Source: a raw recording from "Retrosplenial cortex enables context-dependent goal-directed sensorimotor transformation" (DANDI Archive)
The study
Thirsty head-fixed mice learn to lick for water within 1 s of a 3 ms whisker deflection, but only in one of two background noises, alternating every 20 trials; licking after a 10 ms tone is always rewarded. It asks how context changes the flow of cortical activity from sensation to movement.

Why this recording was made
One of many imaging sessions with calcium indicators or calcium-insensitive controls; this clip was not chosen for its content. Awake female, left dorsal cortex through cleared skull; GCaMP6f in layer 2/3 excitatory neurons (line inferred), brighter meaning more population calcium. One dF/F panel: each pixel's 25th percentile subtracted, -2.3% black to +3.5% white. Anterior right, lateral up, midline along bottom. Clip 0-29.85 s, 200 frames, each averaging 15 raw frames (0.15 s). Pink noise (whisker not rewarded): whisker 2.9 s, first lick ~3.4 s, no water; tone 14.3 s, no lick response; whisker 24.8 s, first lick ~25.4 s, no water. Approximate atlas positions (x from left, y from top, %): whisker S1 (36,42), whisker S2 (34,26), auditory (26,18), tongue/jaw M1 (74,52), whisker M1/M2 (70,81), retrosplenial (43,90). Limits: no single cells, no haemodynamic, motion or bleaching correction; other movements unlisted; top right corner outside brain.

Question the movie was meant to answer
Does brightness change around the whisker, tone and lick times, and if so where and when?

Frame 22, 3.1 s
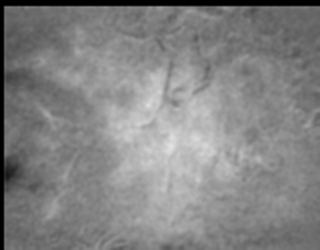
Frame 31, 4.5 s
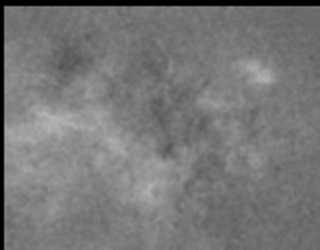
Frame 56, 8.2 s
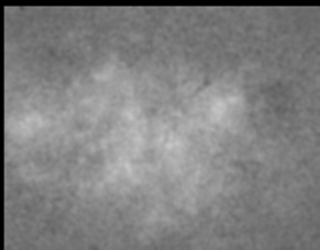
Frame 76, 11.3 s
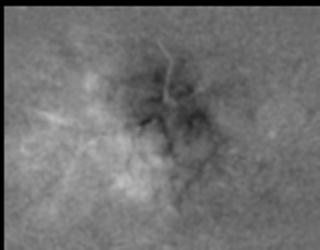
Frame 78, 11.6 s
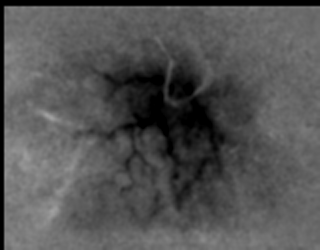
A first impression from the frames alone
Deep branching darkening follows only bursts accompanied by brain shift, not the brightest calcium-like events. Frames: displaced vessel edges and posterior streaks mark movement at 3.1-3.3, 10.2 and 25.2-25.5 s, and each is followed by branching darkening (4.7-5.1, 11.3-12.2, 26.4-27.3 s). The strong medial burst at 20.3 s passes the display ceiling without vessel-edge shift, and almost no darkening follows there. Known: local activity normally dilates arterioles, while movement and arousal also drive cortical blood volume. Inference: body movement, through arousal, autonomic output or pressure changes, may gate these vascular responses more than local excitatory firing does. This would matter for uncorrected widefield data because the artefact would be locked to movement.

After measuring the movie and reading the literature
Brain blood-vessel darkening mostly follows brain movement
In six uncorrected brain movies from four mice, 15 of 16 dark, branching blood-vessel patterns appeared within 3 s after the brain visibly shifted, but one appeared without any shift and 4 of 16 shifts gave no clear pattern, so this fits known movement-linked blood-volume changes and not a strict rule.

Tests that could not be run come first. Separating movement from local firing needs reflectance imaging, body video, or a local block of activity. None exists here, so whether movement 'gates' vessels is untested.

What is seen: in the main movie the brain shifts three times, and all three shifts are followed about 1.2-1.5 s later by a branching, vessel-shaped darkening. The burst at 19-20 s has no detectable shift and no vessel pattern afterwards, only a diffuse darkening elsewhere. But that burst is not the brightest in the pixels that darken (1.62% against 1.93-2.15%), and the first shift, as large as the third, gave about a tenth of the dark area.

All five other movies show movement followed by branching darkening, including a GFP mouse whose marker does not report calcium. Over six movies, 15 of 16 vessel-pattern peaks followed movement within 3 s, where shifted data give 6.9; counting only separate, motion-free peaks it is 12 of 13. The exception, in rec_16214807 at about 12 s, is clear. In reverse, 4 of 16 complete movement episodes gave no clear vessel pattern. The association is therefore strong, but movement is neither necessary nor sufficient.

Could processing have made it? A fixed per-pixel offset cannot create a transient vessel pattern. Clipping hides true peaks and depths, so amplitude ranks are approximate. Averaging 15 raw frames could hide movements much shorter than 0.15 s, including before the exception, and an image-based index misses movement that does not shift the brain. Thirty-second excerpts, many starting 2.9 s before a whisker trial, over-represent licking and truncated three episodes. No duplicate frames were found.

On cause, movement and cortical brightness come together. Among 14 moving events depth tends to follow brightness, not shift. Some bright still events in RD055 are partly blood-volume falls, but those in RD043 and at 25.2 s in rec_16214805 are not clearly so and favour the first reader's view. Published work as reviewed reports that movement-driven dilation depends on local neural activity.

The ordinary account suffices: movement-linked blood volume darkens uncorrected fluorescence. The nearest paper opened, PMC8802326, already describes it, and PMC12119086 describes the same occlusion in GFP. The source passages read do not report it. What remains is a practical caution for these four mice's recordings, not a new finding.

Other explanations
1. Movement gates vessels through arousal, autonomic output or pressure more than local firing (first reader's inference): about 15%. For: the motion association remains after adjusting for brightness, and some bright still events lack darkening (rec_16214807 15.3 s, peak 1.78, dark area 0; RD043 22.2 and 24.6 s; rec_16214805 25.2 s, peak 1.64, motion z 4.8). Against: the RD055 still events in rec_16214807 at 8.8, 15.3 and 24.9 s carry vessel-shaped brightening (r -0.40, -0.43, -0.35), so they are partly blood-volume falls; the RD043 and rec_16214805 ones are less so (r about -0.18 to -0.19) and remain genuine points for this rival. The review PMC8802326 says movement-driven dilation is blocked by local muscimol and not due to heart rate.
2. Pixel-shift artefact: under 5% for the dark phase in the main movie, where edges have gone before vessels darken (concurrent motion z 0.7-3.1). It may contribute to two late peaks elsewhere with motion z 7.0 and 10.7.
3. Normalisation or display: under 3% (see full report).
4. Local activity alone, movement only marking where and how long cortex fires: not separable from the best explanation here.

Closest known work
Nearest: PMC8802326 (passages opened), review. Body motion drives much of spontaneous haemodynamics, brief twitches cause robust blood-volume changes, and these depend on local neural activity. Same: movement-linked vascular signal in awake head-fixed mice. Differs: reflectance with measured behaviour. Left as new: nothing beyond the instance in this dataset.
PMC12119086 (passages opened): haemodynamic occlusion in GFP imaging, inverse to vessel cross-section; licking and chewing move the brain. Differs: mainly two-photon, locomotion and visual stimuli; V1 GFP rose at locomotion onset.
PMC9010417 (passages opened): spontaneous locomotion gives widespread HbT change. Differs: no calcium. It cites Huo 2014 on coupling and decoupling during locomotion, not opened.
PMC7556878 (abstract only): locomotion drives arterial dilation with neural activity.
PMC7758068 (abstract only): arousal state causes blood-volume changes larger than sensory ones.

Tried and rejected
Rejected: 20.3 s as brightest burst; 'only after movement' as a rule; shift size predicting depth. Thresholds: motion z 4-10 and dark-area cutoffs 0.05-0.2 always favoured the moving group (e.g. 14/19 v 4/23; 10/12 v 8/30), and dropping any one movie left the partial motion correlation at 0.25-0.49. One event counted as still (RD043 13.65 s) comes before the motion at 15.0 s, so it is not a clean exception. Cross-event template matches are weaker in RD055 (0.25-0.42) than in main or GFP (0.49-0.65), so the vessels involved differ between events there. Brain-shift literature searches found nothing closer.

